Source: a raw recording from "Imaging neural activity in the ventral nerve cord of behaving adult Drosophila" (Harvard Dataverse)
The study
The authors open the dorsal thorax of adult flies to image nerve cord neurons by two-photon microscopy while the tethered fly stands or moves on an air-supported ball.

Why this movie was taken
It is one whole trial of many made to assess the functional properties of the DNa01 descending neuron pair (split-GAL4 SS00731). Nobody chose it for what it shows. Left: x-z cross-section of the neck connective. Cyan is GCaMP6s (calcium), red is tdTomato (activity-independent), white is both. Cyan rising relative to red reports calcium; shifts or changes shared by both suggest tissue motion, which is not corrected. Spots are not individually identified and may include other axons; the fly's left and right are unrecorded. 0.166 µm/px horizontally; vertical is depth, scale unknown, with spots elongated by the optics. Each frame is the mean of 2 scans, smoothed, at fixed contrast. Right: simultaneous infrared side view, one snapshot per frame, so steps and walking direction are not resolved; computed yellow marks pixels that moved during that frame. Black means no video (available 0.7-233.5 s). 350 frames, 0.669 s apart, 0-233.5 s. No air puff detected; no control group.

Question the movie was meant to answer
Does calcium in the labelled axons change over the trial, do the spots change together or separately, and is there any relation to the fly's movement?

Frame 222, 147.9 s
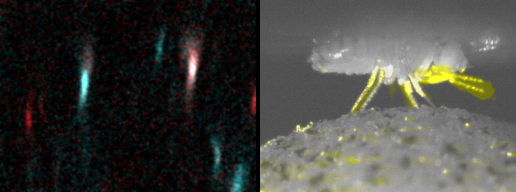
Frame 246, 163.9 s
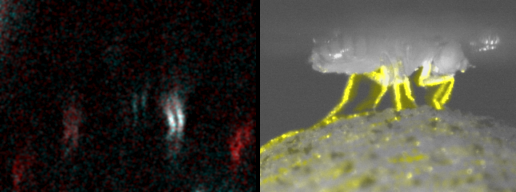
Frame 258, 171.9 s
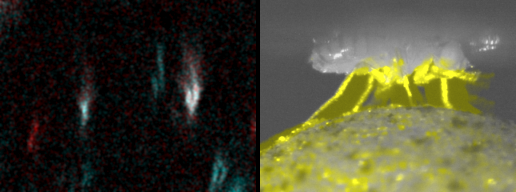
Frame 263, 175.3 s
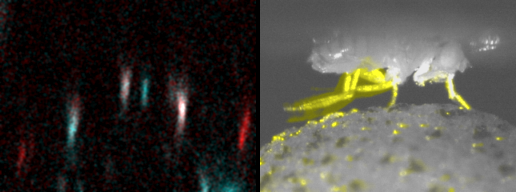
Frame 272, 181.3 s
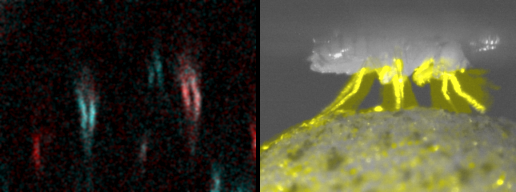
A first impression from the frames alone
One axon of the probable DNa01 pair keeps its calcium through nearly 7 s of standing while the other is low. Seen: the second axon is near even in GCaMP6s and tdTomato at 153.2 s and still so at 159.9 s, with the fly still on a still ball and the first axon tdTomato-weighted. In other rests of similar or greater length (43-48, 61-67, 133-142, 217-226 s) the second axon became clearly tdTomato-dominated, so slow indicator decay alone cannot explain the plateau. The connective lies at almost the same depth at 153.2 and 159.9 s. Known: the related steering neuron DNa02 can fire to one-sided odour drive in flies that are not walking (PMC12279373). Inference: one-sided descending firing that does not become stepping, for example turn preparation, a postural asymmetry, or sensory drive that is gated downstream.

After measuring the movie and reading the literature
A probable steering axon stays active while standing
In one of 21 pauses from four flies, the axon on one side of a probable pair of steering neurons kept most of its calcium signal for about eight seconds while its partner fell to its floor; the fly's next turns were mostly toward what seems to be that axon's side, but that link rests on this one pause.

DNa01 is a left-right pair of descending neurons that steer the walking fly. The first reader saw one stop in which one axon of the probable pair kept its calcium while the other did not. The observation is real, but it is one of 21 stops in four flies.

After alignment, background subtraction and gamma reversal, axon 2's GCaMP/tdTomato ratio fell only from 1.12 to 0.85 between 152.5 and 160.6 s, while axon 1 fell from 0.70 to 0.37. Ball and legs were still apart from foreleg movement at the start. Two other stops began with axon 2 equally high and ended at 0.14 or less of its range; this one ended at 0.70. The decay is several times slower than in any other stop for each of five assumed floors. Depth, saturation and the neighbouring neurite do not explain it, and averaging two scans cannot create an 8 s difference between axons in the same image. The signal does decline steadily, and axon 1 showed milder slow decay at 132-142 s.

Was a turn being held? The evidence is mixed. Across nine stops, asymmetry at the end did not predict the next turn. One equally lopsided stop (frames 116-131) decayed normally and was followed by turns the other way. In favour, rotation fitted from the ball's speckle follows the axon difference in this movie (rho 0.40, 103 pairs; 0.36 without the event), with the same sign but no single significance in the other three. That ties axon 2 to turns toward the camera. After the stop, three of four reliable steps went that way (+12, +20, -8, +24); 1.6% of windows elsewhere are as positive, but 12.5% are as large in either direction. Before it, two steps went that way and the last, best-fitted step was -6. I put a held turn at 0.4.

In the other three movies, both axons fell to 0.19 of range or less in 12 of 13 stops; the exception was weaker and had foreleg movement.

The source passages I read link DNa01 to walking and turning, not to standing. The nearest paper, PMC12279373, shows odour-driven DNa02 activity during immobility and asymmetric odour responses in DNa01. New here is only a DNa01-line case with no known stimulus and both sides recorded. Firing, cell identity and cause are untested; an unseen stimulus or the crossed stance held throughout remains possible. The decisive test is the ball-sensor record of every trial of this line: list the stops with one raised axon and compare turn direction before and after.

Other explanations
1. Slow indicator decay after a strong burst. For: steady decline. Against: 2 of 2 other stops with equal starting levels decay normally. Likelihood 0.1.
2. Motion, depth, saturation, averaging or an overlapping green neurite. For: motion is uncorrected, some pixels saturate, each frame is a mean of 2 scans plus smoothing. Against: averaging spans one 0.669 s frame and cannot make an 8 s difference between axons in the same frame; unsaturated pixels, steady red and co-location agree. An active neurite exactly overlapping axon 2 is not excluded. Likelihood 0.06.
3. Postural asymmetry or static leg force. For: legs frozen in a crossed stance in frames 231-241; unusual hind-leg stance also in the 132-142 s stop with slow axon 1 decay. Against: nothing decisive. Likelihood 0.25; may coexist with a held turn.
4. Unseen lateralised sensory drive. For: one-sided odour drives DNa02 during immobility (PMC12279373). Against: no air puff detected; otherwise untestable. Likelihood 0.15.
5. Movement of parts out of view. Untestable. Likelihood 0.1.
Overlaps mean these need not sum to one.

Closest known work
Nearest, opened in passages: PMC12279373. DNa02 hyperpolarises when the fly stops, yet one-sided fictive odour still drives it during immobility ('latent steering drives'); DNa01 shows similar asymmetric odour responses, and both cells hyperpolarise in a brief stop. Same: one-sided steering-neuron activity without walking. Left as new: DNa01 line, no known stimulus, both axons recorded, about 8 s, in 1 of 21 stops.
PMC12778575 (opened, passages): DNa01 right-left calcium tracks rotation; its heatmaps exclude non-walking times; one-sided persistence in stops not seen in the passages.
PMC6197219 (source, opened): turning correlation.
PMC9605690 (opened, passages): descending populations include rest-active neurons; DNa01 cited for turning only.
PMC11446846 (not opened): halting mechanisms.

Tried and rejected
Asymmetry at the end of a stop predicts the next turn: not supported (9 stops here, rho 0.07). In the others, end asymmetry is near zero in 12 of 13 stops, so they barely test it; after fly2_1600's asymmetric stop the one reliable step is +8, the predicted sign.
A lopsided start is enough: rejected. Frames 116-131 start at axon 2 0.92 and axon 1 0.25, decay normally, and the next reliable steps are -2 and -14, against the predicted sign.
Brief stop 164-166 (asymmetry +0.27) is followed by 0, -14, -6, also against.
Opposite case, 198-214 (asymmetry -0.36): -6, 0, +4, uninformative.
My earlier statement that the last steps before the stop were +34 and +26 left out the -6 step, because the filter counted frame 229 as still; corrected.
Ball fit: the first search reached its ±28 degree limit and was widened to ±40; still frames give mean yaw 1.2 degrees (n=114). Fast walking is aliased, and only 103 of 232 moving pairs passed. The ball circle fits poorly in fly3_1351.
Frame 255 and a few others failed alignment and were dropped from correlations.

